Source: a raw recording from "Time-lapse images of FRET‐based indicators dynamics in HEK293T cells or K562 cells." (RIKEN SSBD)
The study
Clustered protocadherins are cell-surface adhesion proteins involved in neuronal self-recognition. Two separately transfected live HEK293T populations were mixed and imaged 24 h later on an Olympus FV1000 confocal. Here one expresses mouse protocadherin γB2 with the donor mTurquoise2 in EC1, the other γB2 with the acceptor Venus in EC5. Both lack the intracellular domain and have optimized linkers.

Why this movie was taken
It is one matched-pair recording in a collection comparing original with optimized linkers, and matched with mismatched pairs. Top, cyan: donor (405 nm excitation). Bottom, yellow: acceptor excited directly at 515 nm, not a FRET channel. Both show the same 27.6 x 7.2 µm field in one plane; 60 frames, about 1.06 s apart, 0 to 62.8 s. Between frame 10 (9.6 s) and frame 11 (10.7 s), a 515 nm pulse was aimed at an undrawn 2.8 µm circle, about 26% from the left and 35% from the top of each panel, to bleach Venus. In this assay, donor brightening there would indicate FRET. Images are lightly smoothed, with fixed contrast per channel and no drift or fading correction; the brightest donor pixels saturate. Temperature is unknown.

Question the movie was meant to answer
Does donor intensity at the targeted part of the contact change after the pulse, and how do both channels behave there and elsewhere over the minute?

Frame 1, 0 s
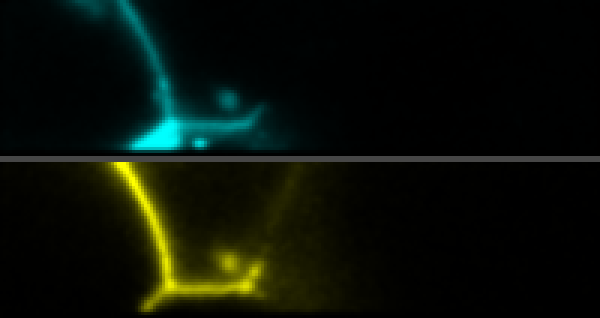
Protocadherin γB2 molecules from two HEK293T populations appear to have gathered where the cells touch. mTurquoise2 and Venus follow the same oblique contact down to a junction and along a second contact, and Venus also continues from the junction as a short third branch along the edge of the donor wedge, probably another contact. Because each tag was expressed in a separate population, this overlap fits γB2 meeting across the cell-cell gap, although light microscopy alone cannot prove binding. Venus is much dimmer along a membrane continuing from the second contact, where donor is scarcely detectable. That membrane is probably a free edge of the acceptor cell, suggesting that partner binding traps γB2 at contacts.

In crystal structures, matched γB2 binds head to tail through EC1–EC4 (PMC5106212), which would bring donor-bearing EC1 near the partner's acceptor-bearing EC5. Removing the intracellular domain should leave this adhesion intact and, in related γ-protocadherins, favours surface delivery (PMC4660814).

Beyond that branch, the saturated wedge has no matching Venus fill, so most of it is probably donor-cell membrane or an internal pool. One punctum beside the second contact carries both tags, perhaps internalised contact membrane or a fold; another carries donor only.

The pulse will bleach Venus on the oblique contact. If Venus is quenching mTurquoise2 there, the donor should brighten locally. Venus is still intact, so donor brightness cannot yet reveal FRET.

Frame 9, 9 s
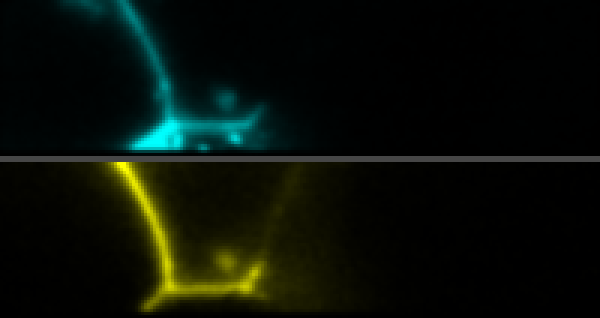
The donor cell is moving small γB2 carriers beneath a contact that itself holds still. On the donor side of the second contact, mTurquoise2 puncta without matching Venus shift and change in number between frames, over distances of up to about a micron. At about 2 s a thin thread briefly joins one punctum to the junctional wedge at the edge of the field, as if a tubule reached between them. The others are probably vesicles, perhaps secretory or endosomal, carried by motors along microtubules, although one-second sampling cannot track each one or give its direction. The wedge also resolves into separate bright bodies on the side facing the second contact by 9 s, which favours an internal donor-cell pool over a sheet of surface membrane.

The two contacts keep their shape, as expected if γB2 is held between the cells. Venus dims by roughly 10–20% along both contacts and in the double-labelled punctum. Such widespread loss before the pulse is probably bleaching by the imaging light, so it must be separated from the targeted loss. Donor on the oblique contact varies by only 1–2%, giving a steady baseline; FRET remains untested.

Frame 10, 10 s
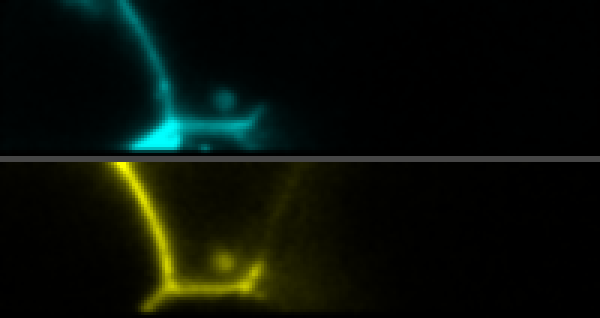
The donor cell's γB2 carriers keep moving while the contacts hold still. Beneath the far end of the second contact, a bright mTurquoise2 punctum is gone within about a second, leaving only diffuse signal, while its neighbour stays near the edge of the field. The missing carrier probably left the focal plane; fusion with the membrane is possible, but one step cannot show it. The gap between bright bodies in the junctional wedge has closed again, which fits a crowded, shifting internal pool, although saturation hides its structure.

The double-labelled punctum looks slightly rounder in both channels, supporting one structure that carries both tags.

On the oblique contact, Venus remains continuous through the targeted stretch, with no local gap, and mTurquoise2 there shows no clear brightening. Intact Venus suggests that this is the last frame before the pulse (9.6 s), although the rounded label cannot prove it. Without visible acceptor loss, steady donor says nothing yet about FRET.

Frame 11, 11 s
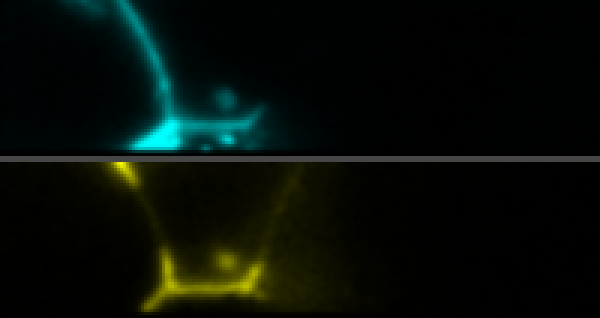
The pulse has destroyed about 87% of the Venus signal along about 3.6 µm of the oblique contact, while the γB2 adhesion itself appears to stay in place. mTurquoise2 still runs unbroken through the gap, so this is acceptor bleaching rather than loss of the contact. The remaining Venus ends abruptly on both sides, showing little mixing of bleached and intact γB2 within about a second, as expected if binding or crowding slows its diffusion.

Within the bleached stretch, mTurquoise2 jumps by about 28% in a single frame, against a baseline that wandered by 1–2%. The gain ends where Venus survives: the second contact, which keeps its Venus, does not brighten. Venus was therefore probably drawing off at least a fifth of the mTurquoise2 emission, as expected for FRET across matched γB2 pairs. Strong yellow-exciting light can itself brighten some cyan proteins by 10–15% (PMC3072413), but two mismatched recordings from this collection lose as much Venus with a donor change of only about 1%, so that artefact is unlikely here.

A bright donor-only punctum is again visible beneath the second contact. It may be the missing carrier back in focus or another one, so fusion is a less necessary explanation.

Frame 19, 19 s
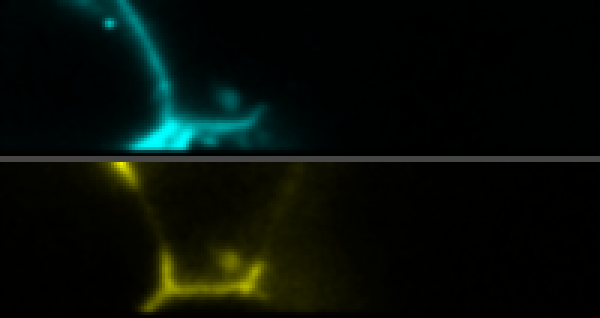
The contact is holding its γB2 molecules nearly immobile: about 8 s after the first bleached frame, the Venus gap has not visibly refilled and its ends remain sharp. Freely diffusing membrane proteins in other cells would typically have blurred edges over this distance, so binding or lateral crowding probably traps acceptor-side γB2. mTurquoise2 stays continuous through the gap and still about 23% above its pre-pulse level, consistent with lasting loss of a FRET acceptor. It has slipped slightly from its peak without any Venus returning, so the slip is probably donor fading.

The donor cell, by contrast, keeps trafficking γB2. At 13 s the oblique contact bulges at one end of the bleached stretch, by 14 s a donor punctum sits there, and it then brightens and moves inward by over half a micron. It may be an endocytic carrier leaving the contact or a vesicle entering focus; because Venus had just been bleached there, its lack of Venus cannot exclude captured contact membrane. The carrier beneath the second contact drifts toward the junction and fades by 18–19 s, while the wedge extends toward it and shows streaks, suggesting a shifting vesicle-tubule pool.

The double-labelled punctum shifts slightly in both channels together, again supporting one structure.

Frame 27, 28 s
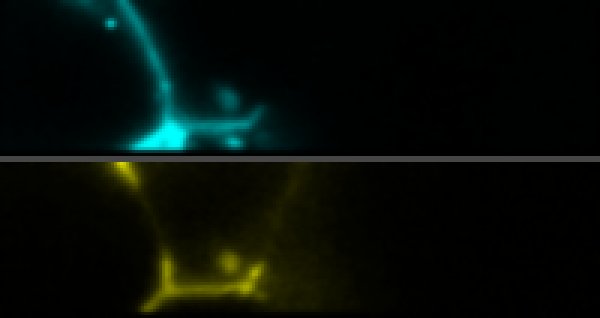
The contact still holds acceptor-side γB2 almost immobile, now about 17 s after the first bleached frame. The Venus gap keeps its width and abrupt ends, and the faint trace inside is fading rather than recovering. A membrane protein diffusing at a typical 0.1 µm²/s would spread nearly 2 µm in that time, so this strengthens the case for trapping. Mismatched pairs in the same collection keep equally sharp gaps, however, so the trap need not be the labelled partner. mTurquoise2 in the gap remains about 19% above its pre-pulse level but is declining gradually. Without Venus recovery, that decline is better explained by donor fading than by renewed FRET.

The donor cell's internal pool keeps rearranging. Beneath the second contact, a punctum brightens beside the wedge at 20 s, fades at 23–24 s while a second spot appears, and a bright one sits about 1 µm farther from the junction by 27–28 s. This could be one carrier reversing its earlier drift or an exchange of carriers. The wedge loses its streaks and becomes compact. By contrast, the punctum beside the oblique contact has nearly stopped, so it is probably tethered or between transport runs.

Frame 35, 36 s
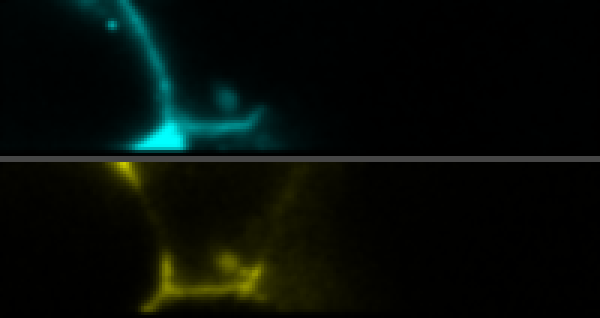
The contact keeps acceptor-side γB2 trapped while the membrane around it remodels. About 25 s after the first bleached frame, the Venus gap has the same ends and only its faint trace, so exchange remains very slow. mTurquoise2 in the gap has now lost over half of its gain, standing about 11% above the pre-pulse level. Donor in unbleached stretches of this contact also weakens slightly, which points to shared fading rather than a returning acceptor.

At the far end of the second contact, Venus spreads toward the double-labelled punctum from about 34 s, nearly bridging them by 36 s, without a matching change in mTurquoise2. The acceptor cell is probably moving a carrier or membrane fold into that space. Because the punctum lies on the acceptor side, its donor tag could come from partner γB2 pulled in with contact membrane, but a surface fold remains possible.

Beneath this contact, donor carriers spread out at 29 s, a bright one reappears farther from the junction at 31 s, and mostly faint signal remains by 35 s. Rapid transport or departure from focus explains this better than fusion, since the contact does not visibly brighten. The punctum beside the oblique contact stays nearly still, again suggesting tethering.

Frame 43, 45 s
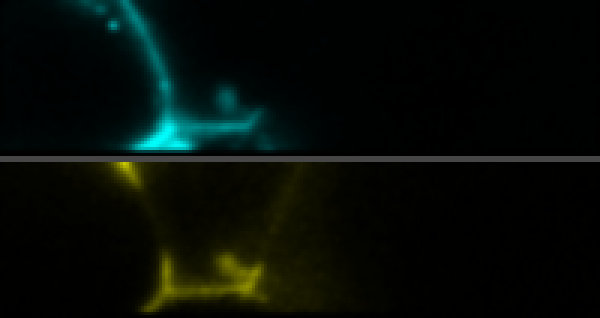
The contact keeps holding acceptor-side γB2 in place, now about 34 s after the first bleached frame. The Venus gap keeps its sharp ends and faint trace, although free diffusion at 0.1 µm²/s would by now have spread molecules across most of it. mTurquoise2 in the gap has sunk to within about 3% of its pre-pulse level. Unbleached stretches of the same contact have fallen below theirs, so the gap is still relatively brighter. Donor fading explains part of the decline; the gap may also seem to lose ground because gradual Venus bleaching elsewhere should be relieving quenching there.

On the acceptor side, the Venus link between the double-labelled punctum and the far end of the second contact persists and is continuous by 45 s, still without matching mTurquoise2. Lasting about 9 s, it is more likely a membrane fold or tubule than a passing carrier.

The donor cell's pool at the junction opens late: the wedge stays compact until about 40 s, then spreads a foot beneath the second contact from about 43 s, probably as vesicles or tubules shift. A second donor-only punctum appears by 44 s near the almost stationary one beside the oblique contact, perhaps a carrier arriving or entering focus.

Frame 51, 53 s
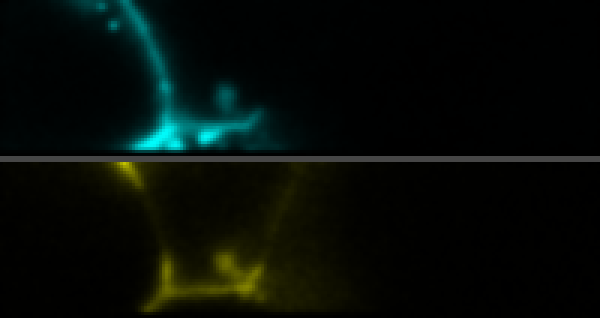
The donor cell is pushing part of its junctional γB2 pool out beneath the second contact. mTurquoise2 first fills the space between the pool's foot and the contact as a diffuse sheet at 46–48 s, then concentrates into a body that is small at 49 s and saturating by 52 s, separate from the wedge. By 53 s the wedge's own foot is splitting too. Venus shows no counterpart, so this is probably a vesicle cluster or tubule bud within the donor cell, budding off or rotating into focus. The contact above does not visibly brighten, so fusion remains unsupported.

About 42 s after the first bleached frame, the Venus gap keeps its abrupt ends and its faint trace has not recovered. mTurquoise2 there is back at its pre-pulse brightness, while unbleached stretches of the same contact have fallen roughly 10% below theirs. The gain has therefore been eroded rather than cancelled by new acceptor, most simply by donor fading. The Venus link to the double-labelled punctum persists, again favouring a fold or tubule, and the two puncta beside the oblique contact barely move.

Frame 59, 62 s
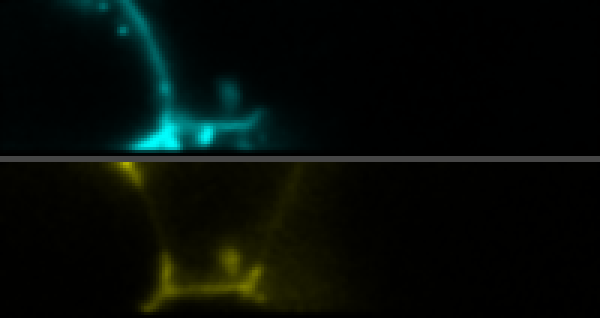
The acceptor cell loses the visible Venus bridge between the double-labelled punctum and the second contact. It thins from about 56 s and is essentially gone by 62 s, while the punctum shifts slightly away, in both channels. A membrane neck may have pinched off, leaving a carrier with γB2 from both cells, but one plane cannot exclude a fold tilting out of focus.

In the donor cell, the body beneath the second contact stretches along it at 54–59 s, then becomes compact again by 61–62 s without joining the wedge. This favours a flexible tubule or vesicle cluster over fusion. The wedge's split foot fills in by 56 s. One punctum beside the oblique contact moves about 0.5 µm, mostly after 59 s, ending closer to the contact, so any tethering was temporary.

About 51 s after bleaching, the Venus gap remains unfilled and its edges have softened by only a few tenths of a micron at most, supporting very slow exchange. mTurquoise2 there has fallen about 6% below its pre-pulse level, but unbleached stretches of this contact have fallen by 12–20%. With no Venus returning, the decline fits donor fading, and the abrupt early gain still fits FRET between matched γB2.

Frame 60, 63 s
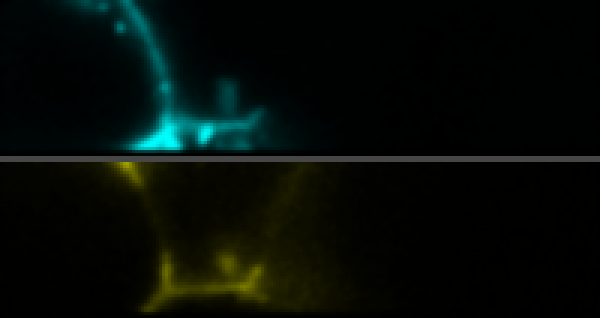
The contact ends the movie still holding acceptor-side γB2 nearly immobile: about 52 s after the first bleached frame, intact Venus stops at both edges of the gap and the faint trace inside has not recovered. mTurquoise2 remains continuous there but ends about 9% below its pre-pulse brightness. Unbleached stretches of the same contact end 13–19% below theirs, so the gap is still relatively brighter by nearly a tenth. The single-frame gain is therefore best read as FRET between matched γB2, and the slow decline after it mainly as donor fading.

The donor cell keeps moving γB2: the mobile punctum beside the oblique contact shifts about 0.2 µm, roughly along it, and diffuse donor signal strengthens beneath the far part of the second contact, probably from carriers entering focus. The compact body there stays separate from the wedge.

The double-labelled punctum dims in both channels and its donor signal looks more elongated toward the contact. No Venus bridge reforms, but this shape makes a tilting fold as plausible as the pinched-off carrier suggested earlier.

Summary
Two HEK293T cells gather γB2 where they touch: mTurquoise2 from one and Venus from the other follow the same contacts (0 s), while Venus is much weaker on a probable free edge. In crystal structures, matched γB2 binds head to tail through EC1–EC4 (PMC5106212), so partner binding probably helps gather γB2 here without its intracellular domain. The pulse removed about 87% of the Venus signal from about 3.6 µm of the oblique contact (10.7 s, first frame after it), but mTurquoise2 stayed continuous, so the contact survived. The gap did not refill by 62.8 s, suggesting very slow exchange. Untargeted Venus also dimmed, by 10–20% before the pulse and to less than half of its starting level on the second contact by the end, probably mainly through imaging bleaching.

The donor cell meanwhile rearranged internal γB2: puncta moved beneath the second contact, others appeared beside the oblique contact (14 and 44 s), and a bright body formed near the junction (49–52 s). A Venus bridge to the double-labelled punctum grew from about 34 s, was continuous by 45 s and disappeared by 62 s.

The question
Yes for the step, with a caveat about what follows. Between 9.6 and 10.7 s, Venus collapses in the targeted stretch and mTurquoise2 there rises by about 28% in one frame, an apparent FRET efficiency of about 0.22. The second contact, which keeps its Venus, does not brighten. In the same collection, three other matched recordings step up by 17–28%, whereas two mismatched ones change by only about 1% despite similar Venus loss. That makes a bleaching-light artefact unlikely and supports FRET between matched γB2. The gain then erodes: donor in the gap is back at its pre-pulse level by about 53 s and about 9% below it at the end. Venus does not return, and unbleached stretches of the same contact end 13–19% below their own pre-pulse level, so donor fading is the likeliest main cause. Gradual Venus bleaching elsewhere, which should relieve quenching there, may narrow the contrast further. Elsewhere, Venus fades gradually and internal donor signal fluctuates strongly. One recording cannot give a reliable efficiency or show what the optimized linkers contribute; a donor-only control and original-linker pairs are needed.

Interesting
1. Acceptor-side γB2 scarcely exchanges over 52 s. Diffusion at 0.1 µm²/s would have spread it about 3 µm, but the gap's edges softened by only a few tenths of a micron at most, implying effective diffusion of no more than a few thousandths of a µm²/s. Trans binding with cis assembly could lock it into a lattice; γB4 without its intracellular domain forms ordered zigzag arrays at HEK293 contacts (PMC11830823). However, mismatched pairs in this collection keep equally sharp gaps, so matching with the labelled partner may not be required. I am confident of slow exchange, but not of its cause; light-induced crosslinking is possible. Test with longer, gentler FRAP at contacts and free edges, using trans- and cis-binding mutants.

2. The double-labelled punctum lies on the acceptor side and gains a Venus bridge for some 25 s. It could be contact membrane carrying donor γB2 into the acceptor cell, or simply a fold. Confidence is low. Test with fast z-stacks, a surface dye and dynamin inhibition.

3. Donor carriers move near contacts without visible Venus or clear fusion. They could be secretory or recycling γB2, or endosomes whose acidity dims any captured Venus. The one that appears at the oblique contact at 13–14 s emerges where Venus had just been bleached, so it could be captured contact membrane. I am confident of movement, not identity. Test with Rab markers, nocodazole and a pH-resistant acceptor tag.

